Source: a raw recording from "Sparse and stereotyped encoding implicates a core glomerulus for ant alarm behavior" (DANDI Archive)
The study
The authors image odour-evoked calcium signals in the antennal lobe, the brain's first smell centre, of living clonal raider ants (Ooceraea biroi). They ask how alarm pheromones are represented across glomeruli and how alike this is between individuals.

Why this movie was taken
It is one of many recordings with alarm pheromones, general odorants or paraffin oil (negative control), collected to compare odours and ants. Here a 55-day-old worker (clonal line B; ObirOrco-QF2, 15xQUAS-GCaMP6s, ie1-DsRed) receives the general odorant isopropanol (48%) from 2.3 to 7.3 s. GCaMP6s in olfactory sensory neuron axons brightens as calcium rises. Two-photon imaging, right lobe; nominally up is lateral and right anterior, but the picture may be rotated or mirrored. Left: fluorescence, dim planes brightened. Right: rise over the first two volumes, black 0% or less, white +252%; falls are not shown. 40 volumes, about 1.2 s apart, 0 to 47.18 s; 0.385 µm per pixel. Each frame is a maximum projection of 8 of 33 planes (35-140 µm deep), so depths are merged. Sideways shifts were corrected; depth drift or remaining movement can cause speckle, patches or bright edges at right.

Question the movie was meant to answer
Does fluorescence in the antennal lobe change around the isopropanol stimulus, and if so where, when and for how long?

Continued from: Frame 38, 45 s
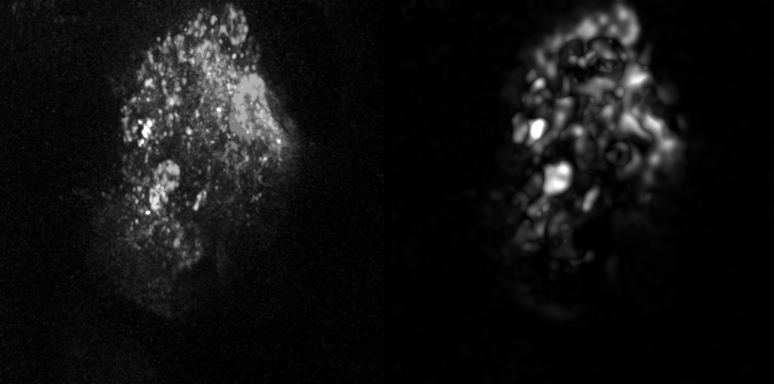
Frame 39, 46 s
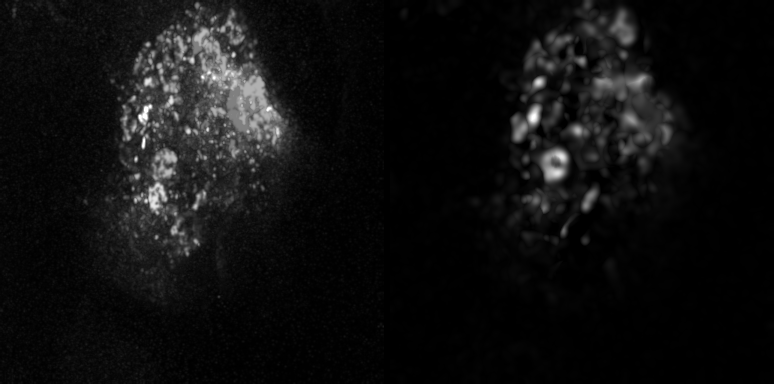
The antennal lobe remains displaced for a fifth volume and has changed position again, so the rises nearly 39 s after isopropanol ended still cannot be read as sensory input. The whole lobe closely repeats its arrangement of 39 s, one volume before the last recoil: the compact cluster keeps a rounded upper lobe above a separate lower clump, a ring-shaped rise replaces the solid one over that upper lobe, and the rise beside the elongated patch has the same straight border. The resting anatomy is no better matched here than at 45 s, so this is not visibly closer to rest. The repeat suggests that muscle contraction holds the brain at a few preferred positions, one of which preceded a recoil before.

The ring may be a glomerulus cut through its middle, with labelled axon terminals concentrated in its rim. Rises along the patch's outer border weaken as its outline changes, while the axon-like streak persists and a thinner process appears below it. The beaded strand's main spot lengthens and its rise narrows with it, again favouring displaced axon, though local firing remains possible.

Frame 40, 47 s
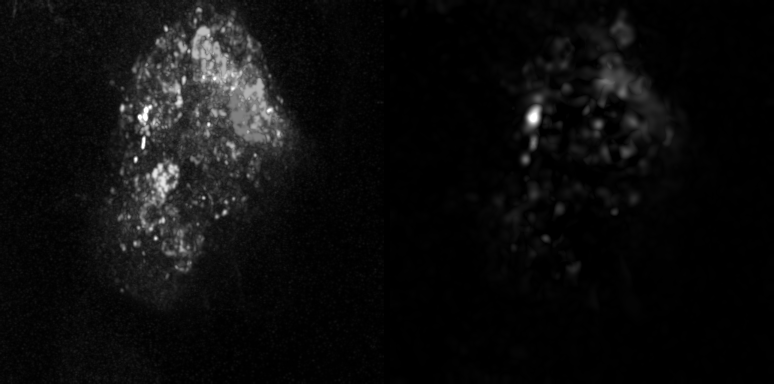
The antennal lobe has recoiled close to its resting position after about five displaced volumes, and most sensory axon terminals again read near baseline. Within one volume the compact cluster becomes a single round body of clumps, while the ring-shaped rise and axon-like streak disappear. Easing muscle contraction probably released the brain.

The beaded strand is the main exception: its main spot stays as bright as when displaced, and two smaller beads line up beside it. The anatomy now matches 27 and 31 s better than the start, so slightly misplaced varicosities in a lobe whose rest position has crept remain likeliest, but lasting calcium in a few axons cannot be excluded. The faint halo around the elongated patch also fits incomplete return.

About 40 s after odour offset, no lateral glomerular response remains. The most credible isopropanol signal is therefore the lateral and middle rise that emerged at 5 to 8 s and had largely faded by 21 s. This ant's paraffin oil trial shows no such sustained lateral rise, whereas a second isopropanol trial in the same ant repeats it in much the same places. That favours odour over airflow, although movement still hides the exact peak and end.

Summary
Olfactory sensory neurons carry odour signals from the antenna to the antennal lobe, where axons sharing a receptor typically converge on one glomerulus. GCaMP6s reports calcium in Orco-expressing sensory axons, not in the projection neurons or local interneurons they contact.

The lobe was at rest at 0 s. Calcium probably rose from about 5 s, during isopropanol (2.3 to 7.3 s), in several neighbouring glomerulus-sized lateral domains, then in the middle and on the opposite side by 7 to 8 s. The lateral rise reached about 40% by 8 s and 46% near 11 s, though movement may have added to the later part, and faded in place from 12 to 18 s. By 21 s most terminals were near baseline.

From 19 s the brain was repeatedly displaced, probably by muscle contraction: briefly at 19 and 22 s, over two volumes at 24 to 25 s and 29 to 30 s, then for longer at about 33 to 39 s and, after a partial return at 40 s, 41 to 46 s. Widespread rises came with rearranged anatomy and collapsed on recoil, so they are mostly mismatched tissue. The lobe was close to rest again at 47 s, except around the beaded strand.

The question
Yes, early in the movie. Fluorescence rises around isopropanol, first in lateral glomerulus-sized domains (5 to 6 s), then more broadly (7 to 8 s). These frames are the best evidence, because the domains brightened in place while resting anatomy stayed largely stable. The signal outlasted the pulse, faded from 12 to 18 s and was nearly gone by 21 s, about 13 s after offset. Its peak near 11 s is uncertain because the compact cluster shifted, and movement at 19 s hid the end of the decay.

In this ant's paraffin oil trial the same lateral domains stay at about 3 to 7% between movements, against 31 to 38% here at 7 to 8 s. A second isopropanol trial in the same ant repeats the lateral rise in much the same places, also from about 6 s. Odour is therefore a better explanation than airflow, though this rests on one control trial. Later strong rises, such as 30 and 41 s, are not credible odour responses. Merged depths prevent identifying glomeruli.

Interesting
1. Sensory axon calcium seems to outlast the pulse by about 10 s, longer than GCaMP6s decay usually explains, and it outlasts the pulse in the repeat trial too. Some fly sensory axons also show calcium that outlasts an odour (PMC5960692), so continued receptor firing is plausible, as is lingering odour. A broad response is notable at 55 days, because in other clonal raider ants concentrated isopropanol drove broad responses at about two weeks but not at two months (PMC11265976). Confidence: moderate. Measure odour clearance with a photoionisation detector and record antennal spikes.

2. The brain's large movements begin about 12 s after offset and repeatedly return to similar positions, sometimes for several volumes. The same ant's brain also shifts repeatedly in the paraffin oil trial, starting near 2 s, so movement does not require isopropanol; head or gut muscle activity is a likely source. Confidence: high for movement, low for its cause. Film the body while imaging, and compare movement across many odour, paraffin oil and blank trials.

3. The beaded strand begins to brighten at about 11 s, grows brighter over later returns to rest, and is also bright during many displacements. The strand is already bright at the start of the paraffin oil trial, which images a slightly different resting position, so varicosities moving into view are likeliest as the lobe's rest position creeps. A few axons may still fire or respond to movement. Confidence: moderate for misplacement. Image single planes faster, correct motion in three dimensions, and co-express a calcium-insensitive reference fluorophore in the same axons.

